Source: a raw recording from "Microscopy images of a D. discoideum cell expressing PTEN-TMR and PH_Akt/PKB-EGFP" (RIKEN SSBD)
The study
The dataset holds two 30-min two-colour recordings made on different days as replicates, with no untreated control. They were made to observe phosphatidylinositol lipid signalling at the membrane without a cAMP gradient, apart from actin-driven movement and cell-to-cell cAMP signalling.

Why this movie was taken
It is one of the two replicates; both fit the same description. It shows a field of many living Dictyostelium discoideum amoebae (strain not stated) in 5 µM latrunculin A, which blocks actin polymerization, and 4 mM caffeine, which suppresses cAMP signalling between cells. Time since drug addition is unknown; no stimulus is reported during filming. Green: PH(Akt/PKB)-EGFP, which binds the membrane lipid PIP3. Magenta: TMR-labelled PTEN, the PIP3 phosphatase, imaged about 0.5 s after green. Overlap looks white. Single spinning-disk confocal plane, 171 µm wide (0.333 µm per pixel); 360 frames, 5 s apart, 0 to 1795 s. No printed clock or scale bar. Light smoothing and fixed contrast per channel; the channels are scaled separately, so their brightness cannot be compared. No drift or bleach correction. Signal outside this plane is not seen. The record does not identify the small or irregular magenta objects.

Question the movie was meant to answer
Where are the PIP3 probe and PTEN in each cell, how do the two distributions relate, and do they change over time under these conditions?

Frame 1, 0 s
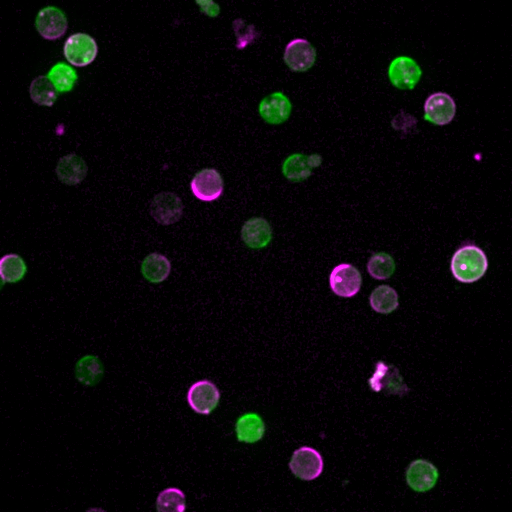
These Dictyostelium amoebae carry both sides of a membrane lipid switch. PI3-kinase makes PIP3 from PIP2, PTEN converts it back, and PH(Akt/PKB)-EGFP moves from cytosol to membrane wherever PIP3 accumulates. In migrating cells, PIP3 typically marks the front and PTEN the sides and rear. PTEN's membrane binding depends partly on PIP2, and other work suggests that PIP3-rich membrane excludes PTEN, which would let the two domains reinforce their own separation. With latrunculin A removing actin-driven protrusion and caffeine damping cAMP relay, the recording asks whether this circuit can polarize the membrane without either, and whether its domains change over time.

The cells are round, about 10 µm across and without pseudopods, as expected without F-actin, yet many are already asymmetric. PTEN forms crescents on several cells. In one, it lines most of the membrane but leaves a gap where the PIP3 probe is weakly enriched, which fits mutual exclusion. Other cells show PTEN around nearly the whole rim, or mainly cytosolic PH probe. Crescents face different directions, arguing against a shared external cue. Overall brightness differs greatly between cells, probably through expression and labelling, so position within each cell is more informative. Internal PTEN-TMR spots may be vesicles or trapped dye. One frame cannot show whether the domains move.

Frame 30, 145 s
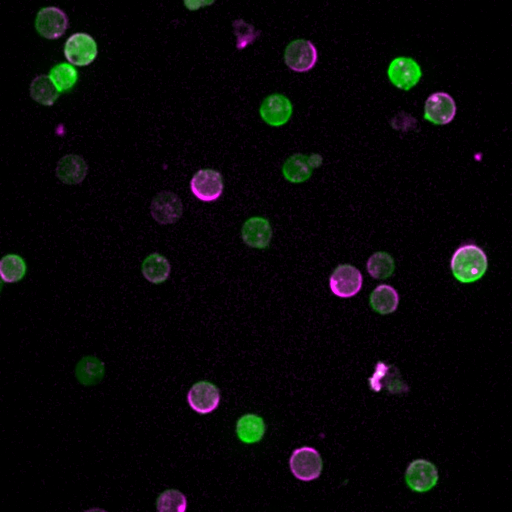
The lipid domains are moving around the membrane without actin. In the large bright cell at the field's edge, PTEN first covers nearly the whole rim, then a PIP3-probe arc opens on one side and appears at successive positions around the edge, returning after about 95 s, while PTEN withdraws from the probe-rich side. Its nearly complete PTEN rim at 0 s was therefore a phase, not a fixed state.

A PTEN-bright cell nearby carries its crescent the opposite way in about 120 s. A small PH-rich spot on this cell's rim holds its position meanwhile, so the domain travels through the membrane rather than turning with the whole cell. Other cells are slower: one PTEN crescent shifts about a quarter turn, and another barely moves.

Differing directions and speeds favour a cell-autonomous circuit. In other latrunculin- and caffeine-treated Dictyostelium, most cells show such travelling PIP3 and PTEN domains (PMC6203803), and the excitable element is probably Ras, because Ras waves persist without PI3-kinases or PTEN (PMC6432713). Probably Ras-driven PIP3 production advances at one edge of the domain while returning PTEN degrades PIP3 at the other.

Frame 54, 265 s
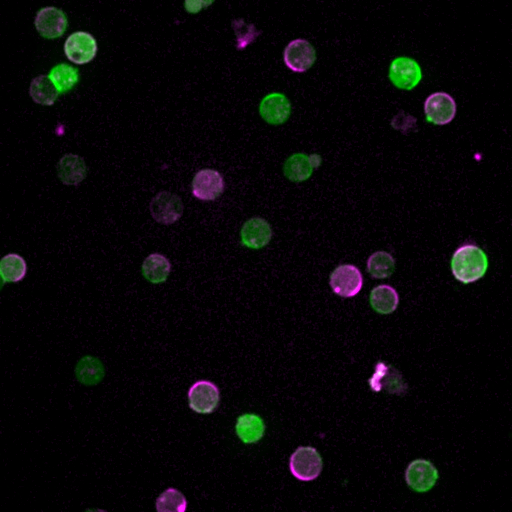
The lipid circuit keeps its domains travelling, and more cells now show it. In the large bright cell, the PIP3-probe arc moves from one side to the next, weakens while PTEN recovers most of the rim at about 205 s, then strengthens on a new side by 225 s. Two cells with PTEN crescents carry them roughly half a turn and a third of a turn or more. In the second, the PIP3 probe now lies where PTEN was, as expected if PIP3 production invades territory that PTEN vacates.

A previously stable PTEN crescent instead holds until about 205 s, then fades almost completely by 265 s, with only weak PH probe spreading along the flank toward the vacated base. The cell's interior PTEN signal falls slightly at the same time instead of rising, so the domain has probably moved out of the plane; release of PTEN into the cytosol should have brightened the interior. Other cells keep fixed patterns, so the circuit may sit at different points of excitability.

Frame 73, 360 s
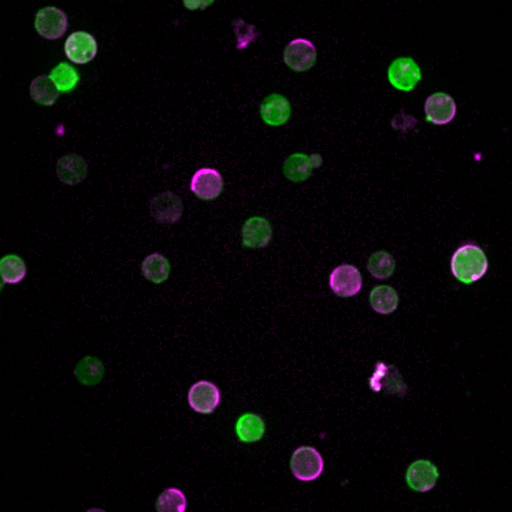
The lipid circuit can drop its PTEN domain, rebuild it and send it around the cell. The PTEN-rich cell that had almost no crescent at 265 s regains one within about 30 s. The new PTEN domain forms on one flank, broadens, then shifts about a quarter turn by 360 s, while the PIP3 probe lines the base where PTEN used to lie. The loss was therefore reversible, and the two lipid domains have changed places. Interior PTEN rises together with the crescent, so a domain returning from above or below this plane is as likely as recruitment from the cytosol.

The fast PTEN-bright cell spreads PTEN from one flank around nearly the whole rim by 290 s, keeps it on the opposite flank, then carries it over the top and back to its starting side by about 345 s, before the domain weakens. This travel runs opposite to the cell's own earlier sense, so a cell can reverse. The PH-rich spot on its rim stays put, which again favours a travelling membrane domain.

The PIP3 probe also changes sides in a PH-bright cell: its arc leaves the base after 290 s and lies over the opposite edge by about 340 s, with faint PTEN filling in the vacated side. Directions and timing still differ between cells, so neighbours are not synchronized.

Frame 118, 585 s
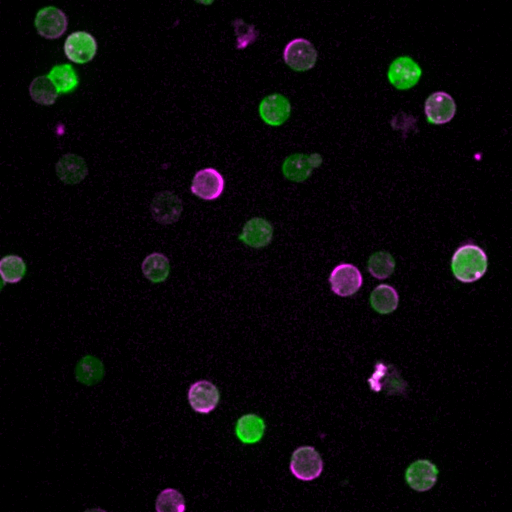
The lipid circuit sustains long circuits around the membrane, and a domain can change direction. One cell's PTEN crescent passes through successive positions almost once around in 225 s. In another, PTEN circles the opposite way, covering roughly three-quarters of a turn in 190 s before weakening. A third PTEN-rich cell shifts its crescent slightly one way by 400 s, then carries it back and on to the opposite side by 585 s. This reversal suggests that direction is not built into the cell, but may depend on which edge of the domain PIP3 production invades.

In a PH-bright cell touching a small round body, the PIP3-probe arc makes nearly a whole lap: it lies on the side away from the body at about 405 s, lines the membrane pressed against the body at 485–525 s, reaches the top by 545 s, weakens, and brightens on the far side again by 585 s. The body stays put, which favours a travelling lipid domain over whole-cell rotation, if the two are attached. Contact with the body does not stop the arc.

Another PH-expressing cell, which had shown brief bumps before, pushes out a small point that persists from about 480 s. With actin polymerization blocked, this is probably a bleb or membrane tether, and does not show that PIP3 caused it.

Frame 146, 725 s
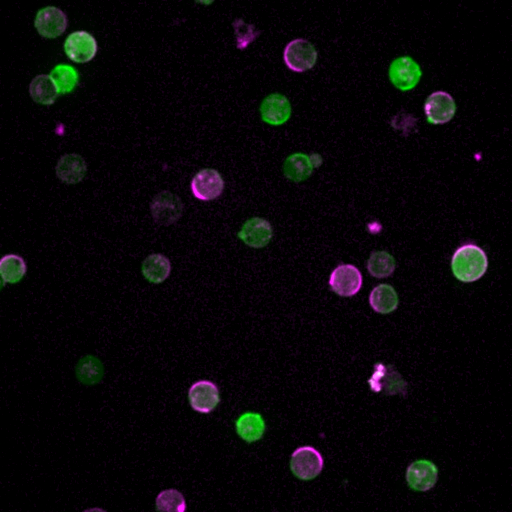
The lipid circuit keeps renewing its domains as they travel, and PIP3 arcs make long journeys even where PTEN is barely visible. In one PH-bright cell, the probe-rich arc passes from one edge over the opposite side and back to near its starting edge in about 140 s. Lipid diffusion alone would blur such an arc, so PI3-kinase probably makes fresh PIP3 along the advancing side while PTEN removes it behind, although PTEN is too faint here to follow.

Over the same period, PTEN crescents cover about three-quarters of a turn in one cell and half a turn, the opposite way, in another. A third crescent moves a quarter turn by 655 s, nearly stalls until 700 s, then continues. Each circuit therefore keeps its own pace, and speed can vary within a cell.

In the cell touching the small body, the PIP3 arc continues in the same sense as before: it leaves the side away from the body, crosses the base by about 645 s and lines the membrane against the body at 685–725 s. The body stays in place, again favouring domain travel over whole-cell rotation.

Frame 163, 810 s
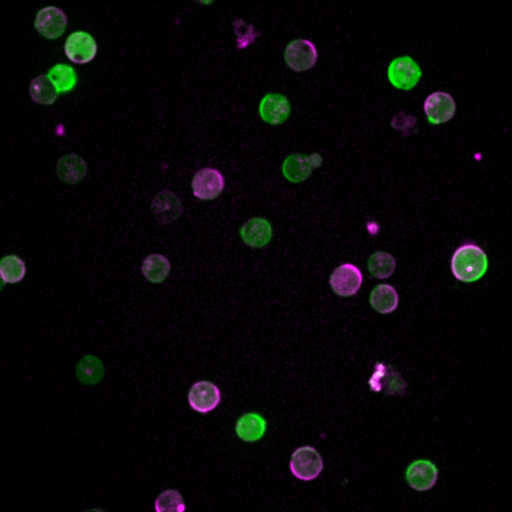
The PTEN and PIP3 domains trade places as they travel, which is the clearest support so far for mutual exclusion. In the lower cell of the close pair, PTEN moves from one flank over the top to the other in about 85 s, and the PH probe comes to line the flank it left. Another PTEN-rich cell moves its crescent a similar distance in the opposite direction, into membrane where weak PIP3 probe lay at 725 s. Probably PTEN degrades PIP3 ahead of it while PI3-kinase rebuilds PIP3 behind.

Pace remains individual. The fast PTEN-bright cell sends its crescent half a turn over the top to the opposite flank by about 780 s, then has it back near the top by 800 s, so it switches back without completing a lap. Another crescent fades by 780 s and returns only weakly, on the opposite side. In the cell touching the small body, the PIP3 arc is now on the side away from it, though the body has not moved.

The pointed protrusion seen since about 480 s is gone soon after 800 s, so it probably retracted, as a bleb or tether could, or left this plane.

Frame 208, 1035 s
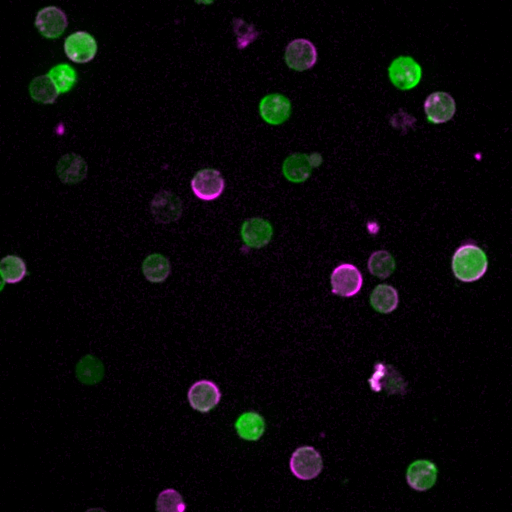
The circuit is still running at about 17 min, and both lipid domains make long laps. In the PTEN-rich cell with only a weak crescent at 810 s, the domain strengthens, then moves over the top and down the far flank to the bottom, more than half a turn in 225 s. Its interior PTEN brightens as the crescent returns and dims again later, so part of the recovery is probably the domain re-entering this plane; it is not evidence of recruitment from a shrinking cytosolic pool.

The uppermost PTEN-rich cell loses its crescent for about 20 s near 830 s, regains PTEN on the opposite flank by 850 s, and from about 950 s carries it in the reverse of its earlier sense. The fast PTEN-bright cell nearly loses its crescent at 1000 s and has a broad one again by 1035 s.

PIP3 is renewed too. One PH-bright cell takes its arc almost once around between 885 and 1030 s, with faint PTEN opposite. In the cell touching the small body, the arc again lines the membrane against the body at 870–920 s, dims as it passes over the top and brightens on the far side by 980 s, so it is travelling, not restarting. The large cell again has PTEN around nearly its whole rim, where a PIP3 arc lay at 810 s.

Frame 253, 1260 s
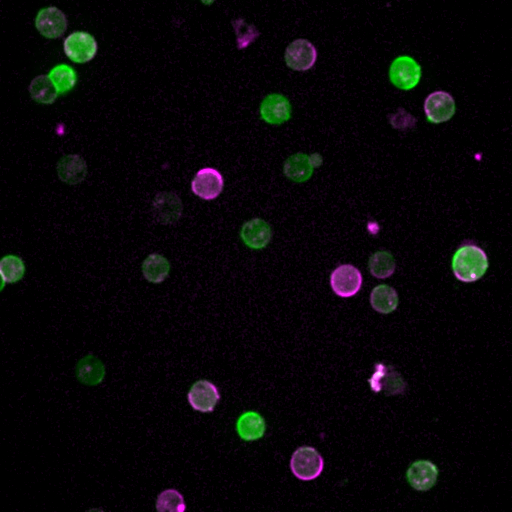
The lipid circuit still resets and moves its domains at 21 min, and one cell suggests how direction can change. In the PTEN-rich cell whose domain had reached the bottom at 1035 s, the crescent continues up the next flank by 1110 s, with PIP3 probe around the base and far flank. Between about 1125 and 1140 s that PIP3 signal fades and PTEN spreads through the base to the far flank, leaving a remnant behind. At 1150 s, PTEN marks two opposite sides, with PIP3 probe reappearing between them. By 1160 s the new side dominates, and its crescent then moves to the top in the opposite rotational sense. Probably fresh PIP3 production split a broadened PTEN domain and left the far part to travel back.

The fast PTEN-bright cell dims its crescent at about 1150 s while its interior stays bright, and has a strong one again about 10 s later, compatible with cytosolic exchange or with travel out of plane. A PH-bright cell's PIP3 arc likewise fades at 1110 s and re-forms by 1150 s. In the large cell, a PIP3 arc has reopened where PTEN lay at 1035 s.

Another PH-bright cell carries short points at 1185–1220 s, mostly gone by 1260 s, probably transient blebs or tethers.

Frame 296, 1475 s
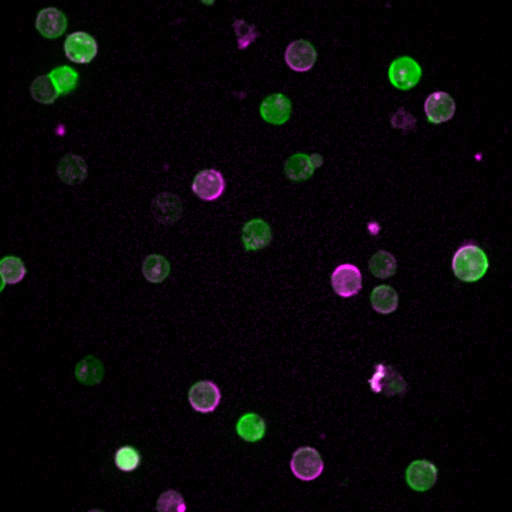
The circuit still drives full cycles at about 24 min, and one cell shows both lipid domains travelling together. In a PTEN-rich cell beside a PH-bright neighbour, PTEN faces that neighbour at 1370 s while the PIP3 probe lines the far side. By 1405 s they have traded places, and by 1475 s PTEN is back near its 1370 s position with the probe opposite again. This is roughly one lap in 105 s, and supports mutual exclusion maintained during travel. Another PTEN-rich cell, beyond that neighbour, apparently carries its crescent the other way, covering over half a turn by 1370 s. In the large cell, PTEN and the PIP3 arc have also exchanged sides since 1260 s.

A strongly expressing cell appears between 1440 and 1475 s, probably a floating cell settling into this plane. Its PTEN rim leaves a gap beside PH probe, but movement during the 0.5 s channel delay could mimic that polarity.

A PH-expressing cell has a new short point at 1475 s, probably another bleb or tether.

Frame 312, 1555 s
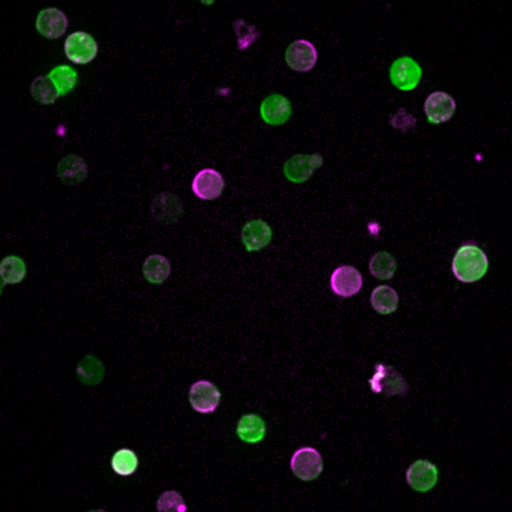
The circuit still drives travelling domains at about 26 min, and one cell shows that PTEN can change sides without a compact crescent circling. In the PTEN-rich cell beside its PH-bright neighbour, PTEN first spreads from one flank around nearly the whole rim by 1515 s. By 1530 s it remains mainly on the opposite flank, with PH probe where PTEN began. Probably PTEN clears the old PIP3 domain before new PIP3 production displaces PTEN at the opposite side. The same cell made the second half of its previous lap as a compact crescent, so one membrane can use both modes.

Two other PTEN-rich cells carry compact crescents roughly half a turn in 80 s, here in the same rotational sense but at different phases. Both therefore keep their own timing. In the large cell, PTEN and PIP3 probe trade sides by 1515 s, and the arc then moves on.

The newly arrived cell looks larger, as expected if it settles into the plane. Its PTEN rim is now strongest on one side, and its slow net drift makes the channel delay a less likely cause of that asymmetry.

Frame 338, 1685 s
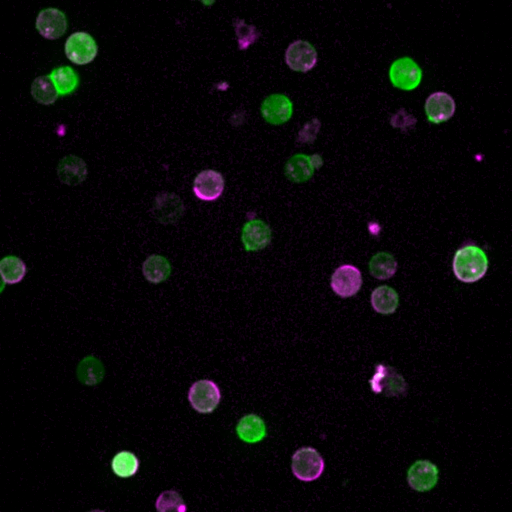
The lipid circuit is still driving travelling domains at about 28 min, with no obvious rundown. In one PH-bright cell, the PIP3-probe arc moves from the lower left flank over the top to the right flank, about half a turn in 110 s. It stays compact throughout, again suggesting local renewal. In the cell touching the small body, the arc also travels without a break: it crosses the base by about 1600 s, dims as it turns the corner at 1610–1625 s, then lines the membrane against the body from about 1640 s. It has kept this direction since about 400 s, roughly one lap every 190 s, so a cell can hold one sense for many laps, perhaps because its shape guides the domain, as membrane curvature does in other latrunculin-treated cells (PMC8479871).

PTEN crescents keep individual paces: one covers about half a turn, another apparently completes a lap the opposite way, and a third lingers before shifting about a quarter turn.

The newly arrived cell now carries PTEN on a different flank. This change supports a mobile domain there too, though its small displacement leaves some channel-delay doubt. A PH-rich point on another cell lasts the whole interval, favouring a tether over a brief bleb.

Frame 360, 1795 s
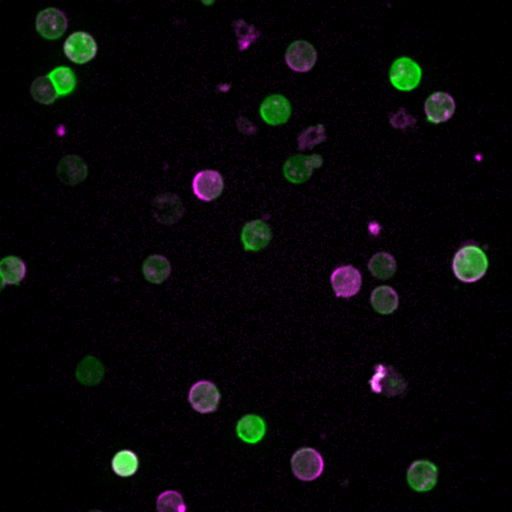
The lipid circuit is still cycling at the end of the 30 min, so the domains are sustained activity rather than a brief response decaying during filming. In the PTEN-bright cell beside the close pair, the crescent moves from the top to the lower right flank by 1740 s and dims as it crosses the base at about 1760 s, then brightens up the left flank and reaches the upper rim by 1775 s, before weakening again. It stays traceable in this plane throughout, so this is most of a lap at varying strength, not a loss and a fresh start elsewhere. In the large cell, PTEN regains most of the rim around 1720 s, then exchanges sides with the PIP3 arc between 1760 and 1795 s.

The newly arrived cell now has PTEN on two roughly opposite flanks, resembling the split seen earlier. The PH-rich point on another cell persists, again favouring a tether.

Across the movie, PIP3 and PTEN mostly occupy complementary membrane, moving with individual timing and direction. This supports cell-autonomous dynamics without actin-driven movement, but PI3-kinase's role and mutual inhibition remain inferred.

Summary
These amoebae carry a membrane lipid circuit in which PI3-kinase makes PIP3 and PTEN removes it. At 0 s the cells are round, as expected without F-actin, yet several already have PTEN crescents, and some show weak PH-probe enrichment where PTEN is absent. By 145 s the domains are travelling: the large cell's PIP3 arc has lapped in about 95 s and PTEN withdraws from it. A PTEN crescent fades by 265 s and returns within about 30 s. Patterns recur at roughly 100–125 s in several cells and 190–230 s in others, while a few drift more slowly. Directions differ between cells; several cells reverse, but the cell touching a small body keeps one direction from about 400 s, with a lap about every 190 s. Travel, whole-rim spreading and exchange of sides continue to 1795 s. PH-rich spots on some rims stay put while domains pass, so the cells themselves are not turning.

Probably PIP3 production invades PTEN-rich membrane on one side while PTEN clears PIP3 on the other. The lack of synchrony and of a shared direction favours a circuit within each cell. In other work the excitable part is Ras, which drives PI3-kinase (PMC6432713), and PIP3 and PTEN inhibit each other (PMC6203803); neither Ras nor PI3-kinase was imaged here.

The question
The movie answers this largely. Where both signals are readable, PTEN forms crescents or nearly whole rims, while the PIP3 probe marks arcs or gaps lacking PTEN; much of each protein remains inside the cell. Rim signals were anticorrelated at −0.39 to −0.79 in 13 of 15 such cells, and near zero when one was shifted in time; most cells in the replicate behave alike. Domains clearly change over time, as shown by the large cell (0, 360, 810 and 1795 s) and by the PTEN-bright cell beside the close pair (0, 360 and 810 s). Exchanges at 725–810 s and 1515–1530 s show complementarity well. Several cells have one marker too faint to compare, and a single plane hides parts of each path. Without an untreated control, the movie does not show how the drugs alter the domains. In other work latrunculin alone gave occasional PIP3 domains, and travelling waves were seen in about 89% of cells with caffeine added (PMC6203803).

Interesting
1. PTEN crescents can dim and return, as at 205–295 s in one cell. Release into the cytosol is one explanation, but that cell's interior dims and recovers with its crescent, which fits a domain leaving and re-entering the plane better. Low confidence for either reading. Fast volumetric imaging and FRAP would test this.

2. A cell can reverse its domain. In one, the PIP3 arc fades at about 1130 s, PTEN spreads through that membrane, PIP3 reappears between two PTEN patches by 1150 s, and the crescent then runs the other way. PIP3 production may split a domain and reset its direction. Moderate confidence for the sequence, low for the cause. Triggering PIP3 locally with optogenetic PI3-kinase would test this.

3. A PH-rich point stays at one place on a PTEN-rimmed cell from 0 to 1795 s, instead of travelling. It could be a tether or bud that traps PIP3, an attached fragment, or simply a cytosol-filled pocket; strong curvature can pin PIP3 waves in other latrunculin-treated cells (PMC8479871). Its persistence is clear; its nature is not. A cytosolic dye, a general membrane marker and PI3-kinase inhibition would separate these possibilities.

